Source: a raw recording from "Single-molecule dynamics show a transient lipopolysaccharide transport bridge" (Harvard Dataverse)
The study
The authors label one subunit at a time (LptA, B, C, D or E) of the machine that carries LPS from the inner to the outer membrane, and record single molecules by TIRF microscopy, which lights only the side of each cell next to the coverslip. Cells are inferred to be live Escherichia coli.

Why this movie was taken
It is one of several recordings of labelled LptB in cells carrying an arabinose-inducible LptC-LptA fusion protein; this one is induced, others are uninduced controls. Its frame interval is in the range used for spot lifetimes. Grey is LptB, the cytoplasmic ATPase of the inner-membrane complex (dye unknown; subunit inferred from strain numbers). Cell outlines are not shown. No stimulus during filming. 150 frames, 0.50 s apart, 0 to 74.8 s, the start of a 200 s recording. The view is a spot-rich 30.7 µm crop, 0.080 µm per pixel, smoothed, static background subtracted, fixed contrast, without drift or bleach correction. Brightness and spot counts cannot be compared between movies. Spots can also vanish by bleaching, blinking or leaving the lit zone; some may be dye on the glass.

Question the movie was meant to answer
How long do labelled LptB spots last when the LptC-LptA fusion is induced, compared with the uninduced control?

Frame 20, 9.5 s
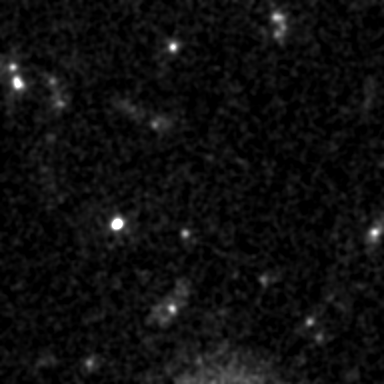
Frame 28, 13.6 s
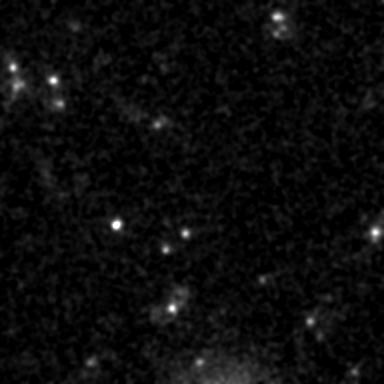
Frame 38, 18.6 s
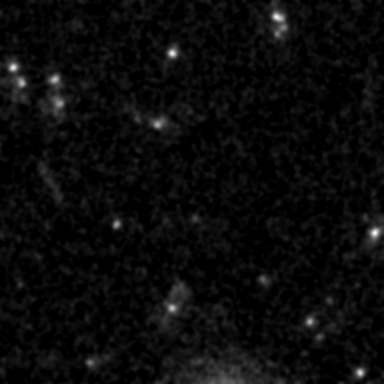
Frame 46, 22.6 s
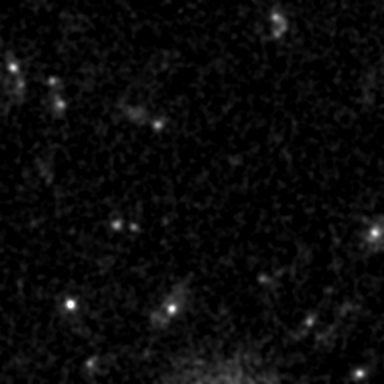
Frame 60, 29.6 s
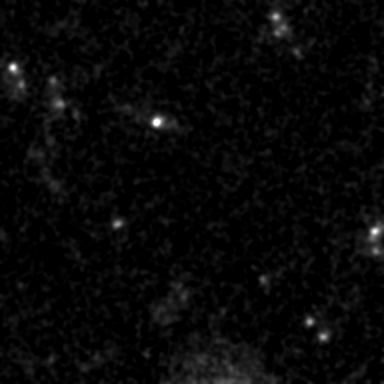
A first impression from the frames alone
One zone about 0.5 µm wide is visited by LptB at least seven times in about 66 s, with dwells from a second to several seconds. Seen: LptB is held here from about 8 to 13 s and about 15 to 21 s, is faint at 31.6 s, then appears at about 51, 53, 58 and 72 s, with a possible faint visit at 67.8 s. By eye all visits lie within a few tenths of a micrometre, and the zone looks empty between them. The notes describe these visits in groups but not as one recurrent hotspot. Positions vary by 0.3 to 0.4 µm, which a single fixed blinking dye does not explain. Inference: several nearby outer-membrane partners (a patch of LptD) may catch passing transporters, with short visits failing to complete a bridge. Alternatively only a small part of this cell touches the lit zone and mobile LptB dips in and out, which would mimic binding.

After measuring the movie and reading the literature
LptB reappears near one end of one cell
In one bacterium, labelled LptB lights up in eleven groups of frames (two of them marginal) within a patch about 0.6 by 1 µm, but the spot wanders, and 34 similar sites turn up in five other movies with and without the fusion protein, so no docking site is shown and the cause of the dark gaps is untested.

LptB is the cytoplasmic motor of the inner-membrane complex that feeds LPS into a protein bridge to the outer membrane. A place where it lights up repeatedly might hold partners that catch passing transporters. That was the first reader's suggestion, with a lit-zone artefact as the alternative.

First, what could not be shown. No fixed cells, LptD label, cell outline or deeper illumination are available, so the cause of the dark gaps is untested. My own earlier evidence that the spot dims towards the cell's edge came out against me: static spots injected into empty parts of the movie with the same brightnesses give almost the same correlation (mean -0.68, as low as -0.91, against -0.84), the value depends on where the midline is drawn, and other sites show no consistent trend. I withdraw it.

What is seen, in one cell: eleven groups of frames above an empty-region threshold, nine clear and two marginal. A rod-shaped haze about 3 µm long lies beneath, so the reader's 'no haze' is wrong. The visits cover about 0.6 by 1.0 µm, and the first two long ones are at most two frames apart. The spot moves: about 0.8 µm within the second long visit, with steps some seven times those of an injected static spot. This is not a molecule pinned to one point.

Similar wide-scatter recurrent sites occur in five of five other movies, 16 in three induced and 18 in two uninduced. Nothing ties the behaviour to the fusion, although counts are not rates.

One feature favours a restricted zone. All eleven groups fall in the upper 45% of a cell whose lower half is lit at about 70%. If visits were independent this would be unlikely (p 0.0004-0.006), but repeated sightings of one slow molecule are not independent and the site was chosen because it was striking.

Smoothing and background subtraction could not create the clear visits. The spot-rich crop favours such sites, the excerpt omits 75-200 s, and projection of a curved membrane can merge positions at different heights.

The nearest work I opened shows inner-membrane Tol proteins restricted by outer-membrane islands through a colicin link, and confinement of TonB. The source paper could not be opened, so whether it analyses returns is unknown. What remains is a description of one cell: slow, confined LptB near one end (about 45%), a blinking slow molecule (30%) or a partner-rich patch (15%). These data do not separate them.

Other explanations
1. One slowly moving dye-labelled LptB that blinks, about 30% (raised). For: usually a single spot, short returns, median dwell 1 s; the midline evidence against it has failed. Against: gradual brightness changes, though 0.5 s frames can average blinks and motion. No fixed-cell control.
2. A patch of several outer-membrane partners catching LptB, about 15%. For: 11 of 11 visits within axial 4-14 of 39 px; uniform placement gives p=0.0004 for 8 and 0.006 for 5 independent visits; five consecutive groups (102-136) share a transverse offset of +3 to +4 px, well beyond localisation error of 0.1-0.33 px. Against: visits are probably not independent, the site was chosen after the fact, the spot drifts within visits, no LptD label, equally found uninduced.
3. Cell tilt or wobble, about 9%. Haze centroid shifts ~1.2 px across the cell, less than the 3-4 px spot shift; tilt could favour one end but the haze profile argues against a strong effect.
4. One fixed dye on glass, about 1%: scatter 308 nm and large steps.
5. Noise: rejected for the 9 clear groups; cannot be excluded for frames 57 and 136.

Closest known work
Nearest opened: PMC5852019 (passages). Inner-membrane TolA becomes restricted and clusters under outer-membrane protein islands when a colicin forms a transenvelope link; single-molecule TIRF. Same: inner-membrane protein held by outer-membrane partners is the mechanism the reader proposed. Differs: Tol-Pal, two colours, broken-link controls, no return visits.
PMC5147803 (passages): TonB and FepA confined to radii of 0.27 and 0.18 µm in live E. coli, with curvature and exposure blur modelled. Same: confinement of similar scale. Differs: protein, no revisiting.
PMC10842706 (source; not openable): title reports a transient bridge; whether returns are analysed is unknown.
PMC9114391 (abstract only): stop-and-go TOM complex. PMC6054660 (abstract only): modelled outer-membrane islands.
Left as new: only the description of repeated LptB visibility in one zone of one cell; no mechanism.

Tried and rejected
Brightness against distance from midline as evidence for leaving the lit zone: withdrawn after static injection. Noise. One fixed dye. Haze as the same molecule in a fast state. Partly lit cell as sole cause. Induction-specific hotspot. A looser site search mixed in crowded cells and faint flicker and was replaced. Counting molecules by plateau brightness: display saturates. Nine searches found no report of LptB return visits; PMC13742822 opened, no match.

Processing: smoothing, background subtraction and saturation could not create 9 clear groups above empty regions of the same frames. The spot-rich crop favours finding recurrent sites, the 75 s excerpt hides later visits, and projection of a curved membrane compresses positions towards the cell edge and can merge different heights into one zone.

